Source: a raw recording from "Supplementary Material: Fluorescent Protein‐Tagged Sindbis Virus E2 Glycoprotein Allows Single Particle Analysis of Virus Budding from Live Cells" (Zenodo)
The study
The authors tag the E2 envelope glycoprotein of Sindbis virus with mCherry and film live BHK-15 (baby hamster kidney) cells by confocal microscopy, to follow the glycoprotein and virus particles in infected cells. Other videos in the set cover a later time of infection, mutant viruses and a Golgi dye; they are separate recordings.

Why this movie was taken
It shows mCherry-E2 virus at 3 h post infection, the earlier of the times filmed. It is the authors' enlarged view of part of Video S1A, at the edge of one infected cell. Red is mCherry-E2, which marks the glycoprotein both in cell membranes and in virus particles, so colour alone does not tell these apart; grey is transmitted light (probably DIC). Single panel, 60x oil objective, 37 °C, 5% CO2; no projection is mentioned. 75 frames, 1.013 s apart, 75.0 s in total (127.8 to 202.7 s on the acquisition clock); about 0.098 µm per pixel, so about 40 × 26 µm. No stimulus during the recording is reported. This is a rendered 8-bit video: the brightest red is saturated, and the time stamp and scale bar were cropped off. The stationary white arrow was drawn by the authors.

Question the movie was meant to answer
At 3 h post infection, where is the mCherry-E2 signal inside, at the edge of and outside the cell, and does it move or change over 75 s?

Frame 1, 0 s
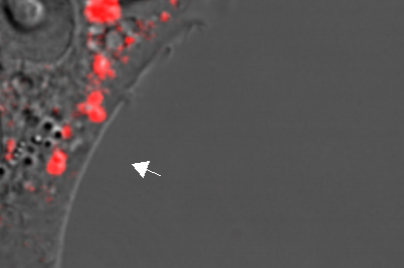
Sindbis virus makes its envelope glycoproteins on the host's secretory pathway. From other work, the E2 precursor pairs with E1 in the ER, passes through the Golgi, is cleaved by furin late in that route and reaches the plasma membrane. There its tail binds nucleocapsids assembled in the cytoplasm, and roughly 70-nm virions bud outward. mCherry-E2 reports both cargo in transit and virions, so this recording asks how far the glycoprotein has travelled by 3 h, and whether it moves or leaves the cell within 75 s.

At this moment the BHK cell holds its detectable E2 inside. The glycoprotein is concentrated in several lobed clusters, about 2–3.5 µm across, lying between the nucleus and the cell margin, with finer puncta around them. These clusters are far too large to be single virions; they are probably packed or merged membrane compartments, whether Golgi-derived, endolysosomal or virus-induced, which this marker cannot distinguish. The nucleus, with its prominent nucleolus, is essentially free of E2, as are most of the dark, round, refractile bodies, probably lipid droplets or vesicles. The plasma membrane, including the stretch near the arrow, shows no continuous E2 lining, and no labelled particles appear outside. Surface E2 or single virions below detection remain possible.

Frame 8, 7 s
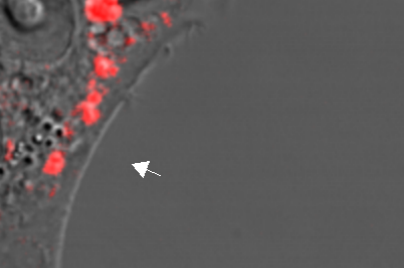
The E2-bearing compartments are mobile and pliable rather than fixed aggregates, but over these 7 s they stay inside the cell. The middle cluster reshapes gradually: its lower lobe draws its outer face about 0.6 µm inward from the margin while its upper lobe barely moves. The cluster above shifts slightly toward the cell edge, and the lowest one leans the opposite way. The neighbouring droplets and cell margin hold still, so this is movement within the cytoplasm, not stage drift. Such mixed, short displacements fit several joined membrane compartments being tugged by microtubule motors or jostled by the cytoplasm, though no filaments are visible to decide.

The smaller puncta also rearrange, especially toward the cell's tapering corner, but their identities cannot be followed reliably at one frame per second, and some probably pass in and out of focus. A faint speck persists just inside the margin near the arrow. No E2 lining builds up at the plasma membrane and no labelled particle is seen leaving, so this motion is not evidence of budding.

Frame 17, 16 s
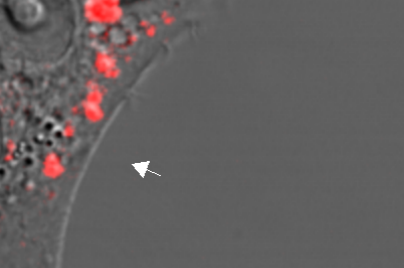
The E2-bearing compartments keep flexing in place, with no net delivery to the cell surface. The middle cluster's lower lobe goes on withdrawing until about 10 s, then swings back toward the margin by roughly 0.6 µm within about 4 s, stopping a little short of where it began, while its upper lobe stays nearly anchored. The cluster above extends a lobe toward the margin, and the lowest one straightens and settles slightly away from its neighbours. This reversal weakens any reading of the earlier displacement as sustained transport. It fits tethered membranes pulled by opposing motors, or passively jostled by the cytoplasm, which these frames cannot separate.

A smaller E2 body beside the refractile droplets becomes more compact but keeps its place, so it may be confined or attached there; a focus change could also sharpen it. Puncta in the tapering corner shift and regroup locally. The plasma membrane still gains no E2 lining, and no labelled particle appears outside, so budding remains undetected.

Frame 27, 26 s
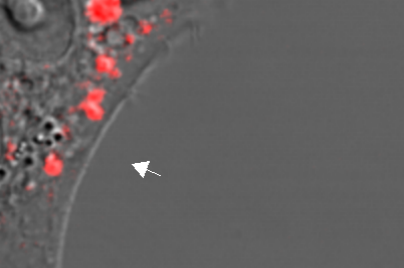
The E2-bearing membranes keep remodelling locally, and the smaller bodies change faster than the large clusters. The small E2 body beside the refractile droplets is compact until about 18 s, shrinks, then by 21 s gives way to a dim, ragged patch that persists in the same place. That weakens the earlier suggestion of a stably compacted, attached body. It may be a loose group of vesicles that spread apart or tilted out of the focal plane; loss of E2 itself cannot be inferred.

The middle cluster holds its position but draws out a pointed extension toward the cell interior, reaching toward a neighbouring punctum. This could be a membrane tubule or a vesicle docking, but overlap within the optical section would look the same. The cluster above nearly sheds its small outer lobe around 23–24 s, yet the two adjoin again by 26 s, so no lasting fission is shown. E2 still neither lines the plasma membrane nor appears outside.

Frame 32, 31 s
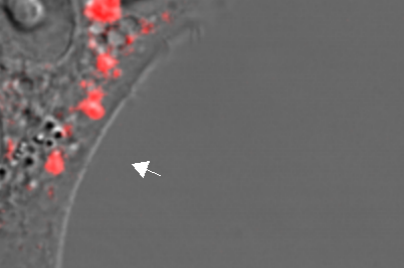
The E2-bearing compartments continue to exchange shapes with the small bodies around them, without moving toward the surface. The small body beside the refractile droplets gathers from a ragged patch into a compact spot by 29–30 s, then loosens again at 31 s in the same place. This recovery argues that E2 was not lost there earlier; vesicles probably regroup or tilt through the focal plane while held locally.

The upper cluster's outer lobe parts from it more clearly from about 29 s and is still separate at 31 s. This could be fission, but the lobe rejoined after its last near-separation, and a thin connection could escape detection. The middle cluster's inward point now nearly bridges to the neighbouring punctum, while its upper lobe narrows, as expected of deformable membranes rather than a rigid aggregate. The lowest cluster draws out away from the tail of the cell. The plasma membrane gains no E2 lining, and no labelled particle appears outside.

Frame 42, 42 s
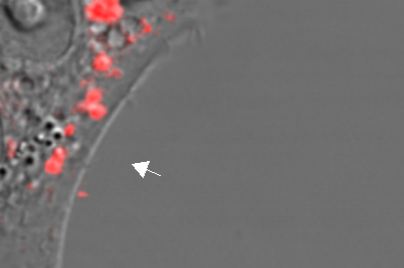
The first E2-labelled object now appears outside the cell, but these frames do not show it leaving. A faint speck turns up about 3–4 µm beyond the margin at 40 s. By 42 s a brighter, streaked object lies roughly 1 µm from the plasma membrane below the arrow. If they are the same particle, it approached the cell. Two micrometres or so in 1–2 s fits a virion-sized particle diffusing in medium, and the streak fits motion during scanning. It could be leftover inoculum, virus released elsewhere or labelled debris. No E2 focus visibly detaches from the adjacent membrane, which still lacks an E2 lining, so budding is not shown.

Inside, the lowest cluster pinches into two lobes by 36 s and keeps that form, while the middle cluster's lobes become rounder and more distinct. This favours joined or abutting membrane compartments. The small body beside the droplets regains a compact form by 33 s and largely retains it, again suggesting local regrouping or focal shifts.

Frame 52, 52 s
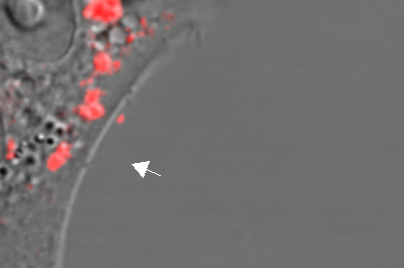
More E2-labelled sightings follow outside the cell, now mostly against its margin, but no departure is resolved. A faint trace on the margin at 43 s may be the first particle; nothing is left by 44 s, so it was not firmly held. At 46 s a bright object abuts the outer face of the margin, near the middle cluster, for a single frame. Faint specks then lie on the margin at 50 and 51 s, and at 52 s a brighter object sits about 0.7 µm outside. If these last are one particle, it moved roughly 1.5 µm in 1–2 s, as a free virion or small aggregate could. Appearing first at the edge would fit release, and the return of signal to the same few micrometres of membrane adds a little weight, but a particle drifting past or entering focus would look the same. No E2 focus is seen crossing the cytoplasm to that spot, and the membrane still lacks an E2 lining.

Inside, the upper cluster's outer lobe closes up against it again, weakening the fission reading. The small body beside the droplets turns ragged from about 46 s and is nearly gone by 52 s, without visibly moving away, so its recovered compactness did not last. The lowest cluster lengthens slightly, to just over 3 µm, and its two-lobed outline fills in, consistent with pliable, abutting membranes.

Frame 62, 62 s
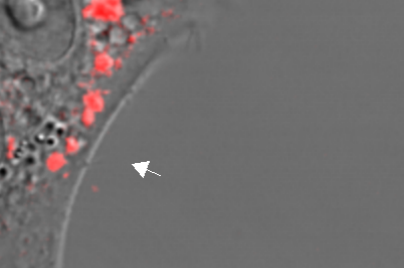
The lowest E2-bearing cluster comes apart into two bodies, the clearest separation so far. It narrows at its middle by 54–55 s, shows a gap by 57 s, and by 62 s its parts lie about 2 µm apart, centre to centre, beside the unmoved droplets. This suggests two abutting compartments pulled apart or one membrane dividing, though a thin tether or an out-of-focus link could remain. A small punctum appears between the lower body and the margin at 60 s and persists; its origin is unclear. In the middle cluster, the inward lobe swings round toward the lowest cluster and a waist forms, again without reaching the surface.

Outside, labelled objects become more frequent: faint streaks 2.6 µm out at 53 s, none at 54 s, then a faint smear at 55 s, bright objects at 56 and 59 s, and a dimmer one at 62 s, all within about 2.6 µm of the margin. Single-frame sightings fit free particles crossing the optical section. A free particle of virion size should wander several micrometres each second (an estimate from its size), so one such particle is unlikely to stay this close for long. The repeated nearness therefore hints at a local source, although a larger or loosely held particle would do the same. No E2 focus visibly leaves the unlined plasma membrane.

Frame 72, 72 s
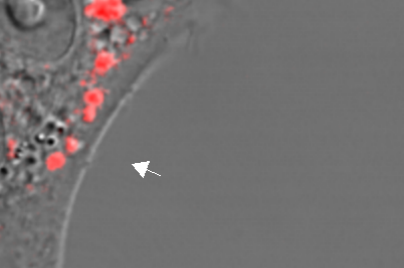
The two E2-bearing bodies that came apart around 57 s remain separate and about 2 µm apart, each holding its place by the droplets. Fifteen seconds without rejoining makes this the most durable separation so far, favouring two distinct compartments, although a fine membrane tether would still go undetected. The middle cluster keeps its waist and drifts by less than half a micrometre, so its lobes stay joined or closely pressed together.

The upper cluster's small outer lobe stands clear of it at 68 s, is still distinct at 70 s, and is no longer seen as a separate body by about 71 s; it may have rejoined the cluster or left focus. From about 69 s a loose string of puncta reaches from the same cluster toward the tapering corner. Its puncta may be vesicles that happen to line up, or a thin tubule lying partly in focus. The punctum between the lower body and the margin fades by about 70 s, with no E2 particle appearing outside, so it probably left focus or moved; its loss is not evidence of exit.

No labelled particle is visible outside after 62 s. That weakens the case for steady local release, though the sightings were sparse anyway. The plasma membrane remains unlined.

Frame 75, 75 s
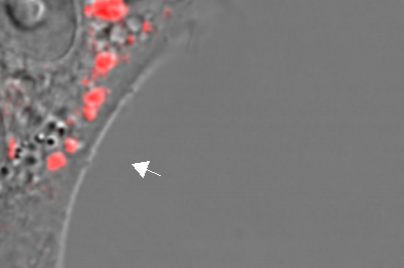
The recording ends with E2 still concentrated in intracellular compartments that flex locally, with no visible shift toward the surface. The two separated bodies beside the droplets hold their places at 75 s, about 18 s after parting, which further supports distinct compartments. The middle cluster's upper lobe broadens slightly toward the margin while its lobes stay in contact. The puncta beside the upper cluster briefly line up as a thin projection at 73 s, then look like a detached, fainter patch by 75 s. A short-lived tubule or vesicles moving through focus could each do this.

No labelled particle is distinguishable outside, and the plasma membrane remains unlined. Over the 75 s, then, this cell shows abundant, mobile internal E2 and only a few fleeting extracellular particles of unknown origin. Surface delivery and budding at 3 h may be sparse, below detection or outside this optical section; the movie does not show that they are absent.

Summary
Sindbis virus uses the host secretory pathway to make and process E2. From other work, E2 then meets cytoplasmic nucleocapsids at the plasma membrane, where virions bud. In this BHK cell at 3 h, detectable mCherry-E2 is concentrated throughout in lobed clusters and puncta between nucleus and margin, probably membrane compartments of unresolved identity. Virus-induced CPV-II vacuoles are reported from about 4 h and are mostly smaller than these clusters (PMC8399458). The clusters flex over seconds without net movement to the surface: the middle one's lower lobe withdraws about 0.6 µm by 7 s, slightly more by 10 s, and mostly returns by 14–16 s. The upper cluster's outer lobe parts and rejoins, and is no longer distinct after about 70 s. The lowest cluster becomes two-lobed at 36–42 s, fills in and lengthens by 52 s, then separates at about 57 s into bodies still apart at 75 s. Such motion fits motor pulling or cytoplasmic jostling of deformable membranes. E2-labelled particles are seen outside only between 40 and 62 s, each sighting lasting one frame, and none visibly leaves the cell.

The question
The movie answers partly. Inside, it is clear: E2 is abundant in clusters and puncta, which move and reshape locally (0, 16, 42, 62 and 75 s). At the edge, no continuous E2 lining forms, whereas a separate, later recording of the same tagged virus (the Golgi-dye movie) shows E2 along the cell margin and its processes. Faint specks touch the margin at 43, 50 and 51 s, and a brighter object abuts it at 46 s. Outside, sparse E2 objects appear within about 3 µm of the cell at 40, 42, 52, 53, 55, 56, 59 and 62 s, then none is distinguishable to 75 s. Their origin is unresolved: release here, release elsewhere, leftover inoculum or debris all fit. In BHK cultures, release is reported to rise markedly only later, at about 9 h (PMC5312085), so little would be expected at 3 h. Budding is neither shown nor excluded in this single optical section.

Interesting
1. The lowest cluster's separation follows loss of the small neighbouring body, which fades in place between about 43 and 53 s, while the cluster lengthens before dividing at 57 s. The body may have left focus, dispersed, or passed material to the cluster; no transfer is seen. Separation is fairly certain; the mechanism is not. Test with fast z-stacks, Golgi and endolysosomal markers, and nocodazole.

2. Extracellular particles appear only during a roughly 22 s window and always in the seventh or so of the visible medium nearest the cell. That is unlike particles spread evenly through the medium, and a single free virion should diffuse away sooner. It could mean local, intermittent release, or a larger or loosely held particle; confidence in release is low to moderate. Test with faster volumetric imaging, labelled capsid, inoculum washout, and blocking new protein synthesis.

3. A tuft of fine projections on the margin between the upper and middle clusters, clear at 0–27 s, is reduced to stubs by about 35 s, while those at the tapering corner persist. None carries detectable E2. The edge may be withdrawing filopodia or retraction fibres locally, but focus change could mimic this; confidence is low to moderate. Test with membrane and F-actin markers, z-stacks and uninfected controls.

